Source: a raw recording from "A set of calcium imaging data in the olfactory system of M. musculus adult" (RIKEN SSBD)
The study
Two-photon GCaMP imaging in living adult mice of olfactory sensory neurons and of mitral/tufted cell dendrites in olfactory bulb glomeruli, with controlled nasal airflow and odor. Series vary airflow rate, odor, dilution, and periodic versus continuous airflow.

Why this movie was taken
It is one trial of many, not chosen for what it shows. It is from the olfactory bulb, mitral/tufted cells (dendrites in glomeruli, inferred); GCaMP variant not recorded. Acetophenone 1:100 and continuous airflow instead of sniff pulses are inferred from file labels; the odor itself may be pulsed. Stimulus times are not recorded; onset near 54 s is inferred from signals in sampled trials of the series. Both panels show the same 509 x 24 µm strip. Top, gray: fluorescence, fixed contrast. Bottom: dF/F against the 47-52 s mean, blurred: black no change, red +30%, yellow +80%, white +150% or more, blue -25%, cyan -50%. There are 207 frames, 0.106 s apart, each the mean of 3 scans, covering 47.0-68.8 s of a 76 s recording. No motion or bleaching correction; detector offset not subtracted.

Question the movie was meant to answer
Does mitral/tufted fluorescence change around odor presentation under continuous airflow, and if so where along the strip, in which direction and with what time course?

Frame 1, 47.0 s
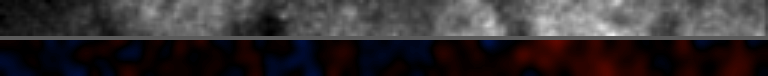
Mitral and tufted cells, the output neurons of the olfactory bulb, each send an apical dendrite into a glomerulus, where it branches into a tuft. There it receives glutamate from sensory axons that all express the same odorant receptor, while periglomerular and short-axon cells inhibit or modulate the exchange. Calcium enters the tufts through voltage-gated channels and NMDA receptors, so GCaMP reports their depolarization and spiking, smoothed over hundreds of milliseconds. The strip probably crosses several glomeruli: mottled bright neuropil forms patches tens of micrometres wide, separated by darker gaps that may be periglomerular cell bodies or vessels.

Breathing normally delivers odor in pulses, and sensory neurons also respond to airflow pressure. Continuous flow should remove much of that rhythm, so the trial asks how the tufts respond to acetophenone without sniff-locked drive. Each could be excited, suppressed or unaffected, depending on its receptor input and local inhibition.

For now the tufts are near rest, about 7 s before the inferred odor onset. Calcium is slightly above its baseline mean in the brightest patch and its neighbour, and near or slightly below it elsewhere. These small deviations could be ongoing activity, but one frame cannot separate that from noise or brain movement.

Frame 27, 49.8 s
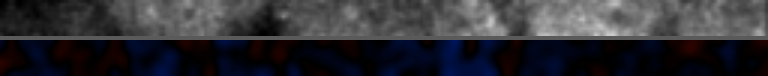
The tufts stay at rest, with no lasting change in calcium in any glomerulus. The slight elevation noted at 47.0 s in the brightest patch was gone within about 0.4 s. Near 48.0 s the patch beside the dimmest end of the strip rose by about 6% across its whole width, then fell back over the next half second or so. By 49.8 s most of the strip is at or slightly below its mean.

In other work, external tufted cells burst spontaneously and mitral cells sharing a glomerulus can depolarize together. This brief rise fits such activity: both halves of the patch rose together, while its neighbour across the first dark gap stayed within 1-2% of its mean. Detector noise would not be shared across one patch, and movement should disturb neighbouring neuropil too, so a small glomerulus-specific event is the likelier reading, though its cause is not seen. The neuropil mottling and dark gaps hold their places to within a fraction of a micrometre. No regular breathing-like rhythm stands out at this sampling. An odor response will have to exceed and outlast these fluctuations.

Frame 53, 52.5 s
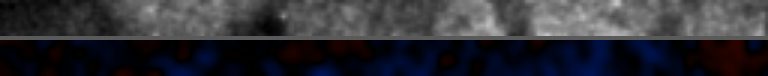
The tufts remain at rest, with calcium hovering around its baseline mean in every putative glomerulus. Weak deviations of a few percent sometimes span much of a patch. The patch beside the dimmest end dipped near 51.6 s and was back near its mean by 52.1 s, while the patch beyond the first dark gap was slightly raised near 51.1 s and slightly low a second later. The patch at the far end, past the brightest one, is faintly elevated at 52.5 s, as it was near 50.7 s, with mixed swings in between. In most patches the two halves of a patch rise and fall together, whereas tufts on opposite sides of the first dark gap do so hardly at all. That is what weak synchronized input to sister cells would produce, and it argues against detector noise or whole-tissue movement as the main source.

Quiet here does not mean silent: dF/F is measured against this same period, so any steady firing, including tonic drive from the airflow, is folded into the baseline and cannot be seen. In rats, mitral cells are reported to fire continuously when nasal airflow is continuous [PMC3027679].

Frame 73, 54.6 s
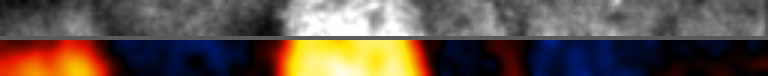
Mitral and tufted cell tufts in two putative glomeruli have begun a strong excitatory response, very probably to acetophenone, though the odor time was itself inferred from signals like this. Both were near baseline at 54.4 s. At 54.5 s calcium beyond the first dark gap was already up nearly 20% and the dimmest end about 6%. By 54.6 s the first has reached about +105% (roughly +80 to +130% across the patch) and the dimmest end about +40%, unevenly. Which led is unresolved, since both begin within one sampling interval. The gaps hold their places, so movement cannot explain this.

The larger response stops sharply after about 95 µm, a plausible glomerular width, dividing neuropil that looked continuous at rest. Sister cells share one receptor's input, and dendrodendritic coupling and glutamate spillover are known to synchronize them. The fast rise probably reflects sensory glutamate release driving spikes and calcium entry.

The intervening patch and the brightest one are each about 5-6% low. This could be lateral inhibition via periglomerular or short-axon cells, or reduced sensory input, but it is still close to the earlier flicker.

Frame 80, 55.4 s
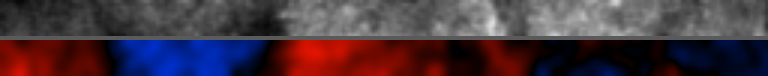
The excited tufts are already losing much of their calcium, while suppression takes hold in the tufts between them. The strong responder was still at about +93% at 54.7 s, fell to about +40% by 55.0 s, lingered near +30% until 55.3 s and is now near +20%. The dimmest end peaked slightly later, at nearly +50%, and at first decayed more gradually. Feedback inhibition or sensory adaptation could cut the initial burst short, as could the end of an odor pulse.

The patch between them sank steadily to about -15%. This outgrows the earlier flicker, so real suppression is now likely. Its cause is not visible: lateral inhibition could do this, but in other work suppressed mitral/tufted calcium was nearly always accompanied by reduced glutamate input [PMC8059884]. Its slow deepening fits calcium clearance after ongoing firing drops, implying those tufts were tonically active at rest.

Other glomeruli follow different courses. The narrow patch beside the strong responder rose to about +20-25% at 54.7-54.8 s, slightly after it, dipped near 55.3 s and is rising again. The brightest patch moved oppositely, down to about -14% at 55.0 s and up to +8% near 55.3 s, before returning to baseline.

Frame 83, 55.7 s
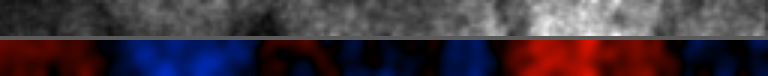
The tufts in the brightest patch abruptly become active, about 1.1 s after the first glomeruli responded and just as those lose the last of their excitation. Calcium there was slightly below baseline at 55.5-55.6 s, then rose across the whole patch to about +17% within one frame. Such a fast, shared rise suggests a synchronized burst among sister cells. Weaker or slower receptor input, release from early inhibition or a spontaneous burst could each cause it; one frame cannot say which, or whether it will last.

The strong responder slid from about +20% to near baseline, while the dimmest end remains modestly raised at about +8%. The patch between them stays suppressed at about -11 to -15%, so its suppression now outlasts its strong neighbour's excitation.

The narrow patch rose to about +10% at 55.5 s and fell to about -6% as the brightest one rose, the second time in a second that the two have moved oppositely. Lateral inhibition would fit, as would a common drive that reaches them at different times. The gaps and cell-sized dark spots in both patches keep their places, so a focus shift is a poor explanation.

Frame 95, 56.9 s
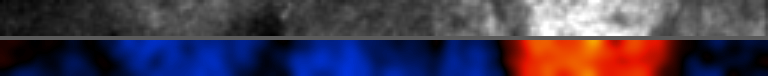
The tufts in the brightest patch now fire in a rhythm rather than a single burst. Calcium there rose to about +30% at 55.8 s, fell to near baseline at 56.1 s, reached about +40% at 56.4 s, sank to +8% by 56.7 s and is again near +40%, so the peaks grew at first and have now levelled off. The narrow neighbour alternates with it, up about 10-12% at 56.1 and 56.7 s and about 10% below baseline at the peaks. The opposite swings of both patches near 54.8-55.5 s fit the same spacing and were probably the first cycles, which would make the rhythm begin with the odor response.

The regular 0.6 s spacing could reflect residual breathing, since mitral and tufted cells in different glomeruli are known to prefer different respiratory phases, or pulses in odor delivery. Reciprocal inhibition is another possibility. In anesthetized rats continuous nasal airflow without odor produced no slow bulb rhythm [PMC3027679], and none stood out here before odor, so odor seems to be needed to reveal it.

The strong responder has sunk to about -14%, which could be post-excitatory inhibition. The patch beside it stays suppressed at about -15%, and the dimmest end has returned to or slightly below baseline.

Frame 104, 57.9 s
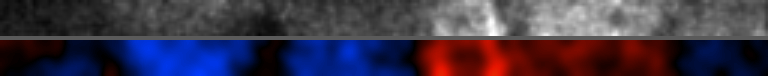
The tufts in the brightest patch keep cycling, with peaks that have stopped growing. Calcium there fell from about +40% at 57.0 s to +10% by 57.3 s, returned to about +40% at 57.6 s, and is down to about +10% now. The troughs stay above baseline, so modest excitation, or calcium not yet cleared, probably lies beneath the bursts.

The narrow neighbour again alternates: raised about 16% at 57.3 s, about -11% at 57.6 s and +18% now, with its own peaks slowly growing. Repetition every 0.6 s makes coincidental bursts unlikely. Opposite preferences for residual breathing or pulsed odor, or reciprocal inhibition, remain plausible. Movement is a poor explanation, because the neuropil mottling and dark spots in both patches look the same in either phase.

The strong responder remains near -12 to -16%, and the patch beside it has deepened slightly to about -18%. This suppression is mostly steady, suggesting sustained inhibition or withdrawn tonic drive, although the strong responder carries a small ripple of a few percent that rises with the narrow patch.

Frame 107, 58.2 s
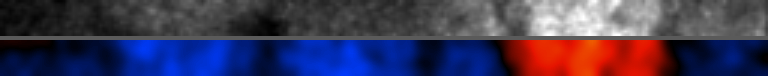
The tufts in the brightest patch have entered another burst, about 0.6 s after the last, so the rhythm continues, this time with a lower peak. Calcium there climbed from about +10% to +30% between 57.9 and 58.1 s, rose across the whole patch, then levelled off near +31% by 58.2 s. The sister tufts are probably depolarizing together, with spike-driven calcium entry now nearly balanced by clearance.

The narrow neighbour fell from about +18% through +9% at 58.0 s, when both patches were partly active, to about -10%. This graded handover fits opposite phases of a shared rhythm at least as well as one patch silencing the other. Falling below baseline at each peak of its neighbour suggests that ongoing firing in the narrow patch is cut as well as its burst ending.

The patch beside the strong responder stays near -17 to -18% throughout, showing suppression that does not follow the cycle. The strong responder slips from about -12 to -17% as the narrow patch quietens, a small ripple on a steady suppression. The far end is weakly low, at about -7%.

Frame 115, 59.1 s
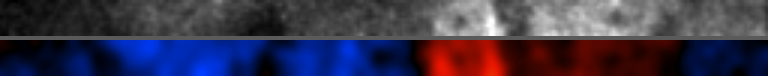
The tufts in the brightest and narrow patches complete another alternating cycle and are partway through the next, extending the rhythm to more than 3 s. Calcium in the brightest patch fell to about +10% at 58.5 s, peaked near +34% at 58.8 s, and is back near +8% now. The narrow patch ran opposite: about +18% at 58.5 s, about -8% at 58.9 s, roughly +22% now. Its peaks, 0.6 s apart, match its neighbour's, and both patches are moderately raised during handovers, so a shared drive with opposite phases remains plausible.

The narrow patch's cell-sized dark spot, perhaps an unlabelled cell body, was there at rest and keeps its place and relative darkness as the dendrites around it brighten and dim. The brightest patch's spot does the same. Tissue moving in and out of focus should change these structures, so the alternation is probably real calcium activity in two sets of tufts.

The strong responder stays at about -13 to -18%, rippling slightly with the narrow patch, and its suppressed neighbour holds near -17 to -19%, so their sustained inhibition, or lost tonic drive, persists largely independently of the cycle.

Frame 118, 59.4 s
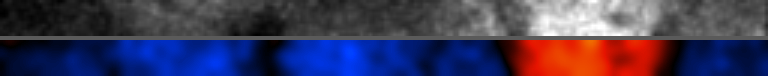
The tufts in the brightest patch enter another synchronized burst, close in height to the last two, so the rhythm continues at a steady pace. Calcium there rose from about +8% at 59.1 s to +33% at 59.4 s, roughly 0.6 s after the last peak. Recent peaks of 31-34% are somewhat below the roughly 40% reached at 56.4-57.6 s, while the narrow patch's peaks have grown from about 10% to over 20%, so the balance between the two is shifting slowly toward the narrow patch. The narrow patch fell over the same 0.3 s from about +22% to -10%. Both were moderately active at 59.2 s, so the handover is again graded, as expected if two receptor inputs or local circuits prefer opposite phases of one drive.

The dark spots in the two patches, perhaps cell bodies, stay put through this handover, which again favours dendritic calcium over movement.

The suppressed neighbour of the strong responder remains near -17%, without following the cycle. The strong responder moves only a little, from about -13 to -19% as the narrow patch quietens.

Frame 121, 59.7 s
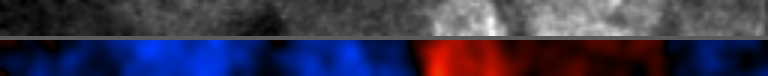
The tufts complete another handover: the brightest patch quietens while its narrow neighbour becomes active, so the alternation continues about 5 s after the first odor-like response. Calcium in the brightest patch fell from about +33% at 59.4 s to +11% by 59.6 s and only about +6% now. The narrow patch rose from about -10% through near zero at 59.5 s to about +21%, roughly 0.6 s after its last peak.

The narrow patch began rising while its neighbour was still strongly active, which fits a shared rhythmic drive with opposite phase preferences better than simple release from its inhibition. At about 1.65 cycles per second, with successive peaks spaced within a few hundredths of a second of 0.6 s, the drive is strikingly regular. Residual breathing is plausible, especially if the mouse is anesthetized, though its state is not recorded; so is an odor delivered in pulses, which the labels do not exclude.

The suppressed neighbour of the strong responder stays near -16 to -19% through the switch. The strong responder rises slightly, from about -19 to -14%, as the narrow patch becomes active, so it may receive a little of the same rhythmic drive or some of its neighbour's stray light.

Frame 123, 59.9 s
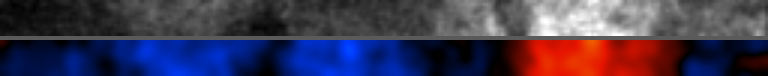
The tufts in the brightest patch start their next synchronized burst while the narrow neighbour shuts down, so the two trade places again in about 0.2 s. Calcium in the brightest patch climbed from about +6% through +15% at 59.8 s to +29% now, roughly 0.5-0.6 s after its last peak. The narrow patch fell from about +21% through +12% to about -3%. Both were moderately active midway, as in earlier handovers, which again suggests one rhythmic drive with opposite phase preferences.

The falls are quick, but the strong responder also lost over half its signal between 54.7 and 55.0 s, so clearance and indicator decay here are fast enough for tufts to be followed cycle by cycle. With the neuropil pattern unchanged between phases, real calcium swings are the best reading.

The suppressed neighbour of the strong responder stays near -16%, so its sustained inhibition, or lost tonic drive, still ignores the cycle. The strong responder, at about -14 to -17%, shows only its small ripple.

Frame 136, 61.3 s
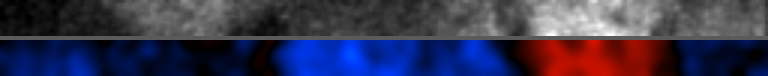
The tufts break out of their alternation: the brightest patch prolongs its activity while its narrow neighbour stays silent. One normal handover came first, with calcium in the narrow patch at about +19% at 60.3 s and the brightest near +7% just after. The brightest then climbed for longer than usual, to about +43% at 60.8 s, its highest peak, and 0.8 s rather than 0.6 s after the last. The narrow patch should have peaked about then, but had sunk to about -17%. By 61.3 s the brightest had eased to about +19%, yet the narrow patch was still near -15%.

The narrow patch did not rebound as its neighbour eased, so release from inhibition alone does not make it fire; it probably needs the rhythmic drive, which seems to have stopped. The neuropil pattern holds, so movement does not explain the break.

The patch beside the dimmest end recovered from about -18% to -3%, starting near 60.4 s, before the brightest peaked, probably as inhibition lifted or tonic drive returned. The strong responder deepened slightly to about -20%. Several glomeruli thus change state within half a second, about 6 s after the response began. Odor ending or a change in breathing could underlie this; neither was recorded.

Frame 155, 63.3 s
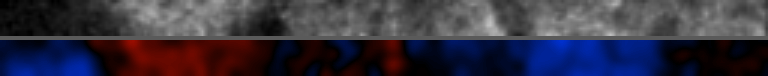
The tufts reverse their roles: the last excited glomerulus falls below rest while the long-suppressed ones recover. Calcium in the brightest patch dropped from about +19% to near baseline by 61.6 s, crossed below it by about 61.8 s and settled near -13 to -15%. No further bursts or handovers appear, so the rhythm has probably stopped. Sinking below baseline implies that these tufts were also tonically active at rest.

The patch beside the dimmest end was back at baseline by about 61.5 s and then overshot, reaching about +6% at 62.3 s and +11% now, perhaps a rebound after inhibition. The strong responder stayed near -18 to -20% until about 61.9 s, then climbed gradually to baseline or just above. The narrow patch partly recovered to about -5%, but the dimmest end remains near -10%.

These opposite changes argue against bleaching or uniform drift. Odor withdrawal or changed breathing could reset the network. Release from the brightest patch's inhibition might help the strong responder, but the first patch began recovering while the brightest was still active.

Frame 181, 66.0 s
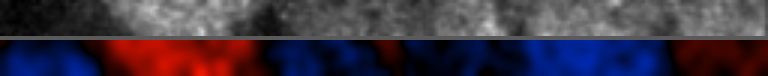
The tufts settle into a slow after-state in which one once-suppressed glomerulus stays active and the last excited one stays below rest. Calcium in the patch beside the dimmest end rose from about +11% to +15-17% near 64.2-64.7 s, eased to about +10% at 65.2 s, and is now about +20%. It has been raised for nearly 4 s, which is long for a simple post-inhibitory rebound. Sustained release from inhibition, an odor-off response or renewed tonic drive are better candidates; in mouse bulb, juxtaglomerular neurons are known to respond to odor offset [PMC3578271]. Its fluctuations span the whole patch but not its neighbour across the gap, as expected if sister cells share them.

The brightest patch stays near -15% with no burst, supporting the view that its rhythm has stopped. Its tufts are probably still inhibited or deprived of tonic input. The dimmest end also remains low, at about -8%.

The strong responder rose slightly above baseline, to about +5% near 64.0 s, then slipped to about -3 to -5% by 65.6-66.0 s, so its recovery is not secure. The narrow patch wavered at or slightly below baseline. The far end rose to about +9% at 65.1 s, fell back and is weakly raised again, possibly spontaneous activity.

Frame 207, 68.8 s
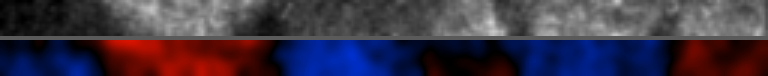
The tufts of the strong responder slip back into suppression while their neighbour across the first dark gap stays active, so the network has not returned to its pre-odor state about 14 s after the first response. Calcium in the strong responder sank from about -3 to -5% to roughly -14%, deepest in the half nearest that gap. No strong excitation preceded this relapse, so the post-excitatory inhibition proposed earlier cannot easily explain it alone; renewed lateral inhibition or lost tonic drive is more likely.

The active neighbour eased to about +13% at 67.4 s, then regained roughly +17 to +23%. The strong responder kept sinking through that dip, which argues against tight, moment-by-moment inhibition between them.

The brightest patch stays below rest without bursts, easing from about -15 to -10%, and the dimmest end remains slightly low. The far end fluctuates between baseline and brief rises of up to about +13%. These opposite signs argue against uniform bleaching, and the neuropil stays in register, though slow focus drift cannot be fully excluded. Whether the after-state outlasts the odor is unknown, because its offset was not recorded.

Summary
Mitral and tufted cells receive odor signals from receptor-specific sensory axons through dendritic tufts in glomeruli, where interneurons also inhibit them. GCaMP reports the tufts' calcium, a slow proxy for depolarization and spiking. From 47.0 to 54.4 s, calcium stayed near baseline in every putative glomerulus, with small fluctuations shared within patches. From 54.5 s the patch beyond the first dark gap rose to about +105% and the dimmest end to nearly +50%; most of this was lost within about 1 s. The patch between them sank to about -15 to -19%, and the strong responder later fell to nearly the same level. From 55.7 to 60.8 s, the brightest patch fired repeated bursts about 0.6 s apart, reaching +30-43%, while its narrow neighbour alternated with it until 60.3 s. The rhythm then stopped: by 63.3 s the brightest patch was below baseline and the formerly suppressed patch above it. At 68.8 s that patch was still raised and the strong responder suppressed again. Lateral inhibition and lost tonic drive could both explain the suppression; in other work suppressed mitral/tufted calcium usually came with reduced glutamate input [PMC8059884].

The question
Yes, fluorescence changes around the inferred odor onset, with direction and timing specific to each patch. The strong responder and dimmest end rise fast and briefly (54.5-54.6 s), then both fall below baseline. The narrow patch follows within about 0.2 s, the first of its regular peaks. The patch between the first two is suppressed without prior clear excitation (55.4 s) until about 60.4 s, then recovers and rises above baseline. The brightest patch first dips to about -14% (55.0 s), becomes clearly active about 1.1 s after onset and then cycles (58.2, 59.9 s) before falling below baseline. Several patches change state together near 60.4-60.8 s, so the drive may have lasted about 6 s. Several remain off baseline at 68.8 s.

The movie answers partly. The changes are clear against the quiet baseline, and tissue position is stable, but a single trial without recorded odor times, breathing or an odor-free control cannot prove that acetophenone or continuous airflow caused them. The uncorrected detector offset makes fractional changes too small, most of all in the dimmest end.

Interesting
1. The brightest and narrow patches alternate at about 1.65 cycles per second despite inferred continuous airflow. The narrow patch's peaks keep this spacing from the first odor response to 60.3 s, and no such rhythm is clear before or after. Residual breathing or pulsed odor with opposite phase preferences is plausible, reciprocal inhibition less so. I am sure of the alternation and fairly sure it is neural, because the neuropil pattern and dark spots do not change between phases. Recording respiration and valve times would identify the drive.

2. The patch beside the dimmest end switches from suppression to activity lasting at least 6 s. This could be an odor-off response, sustained disinhibition or returning tonic drive. The sign change is convincing, its cause unknown. Varying odor duration with recorded valve times would show whether it follows offset; imaging sensory axons alongside would test for changed input.

3. The strong responder relapses to about -14% by 68.8 s without renewed strong excitation. Slow lateral inhibition or lost tonic drive could explain this; confidence is moderate, since slow focus drift cannot be fully excluded. Repeated trials, odor-free trials and local GABA receptor block would help separate these.

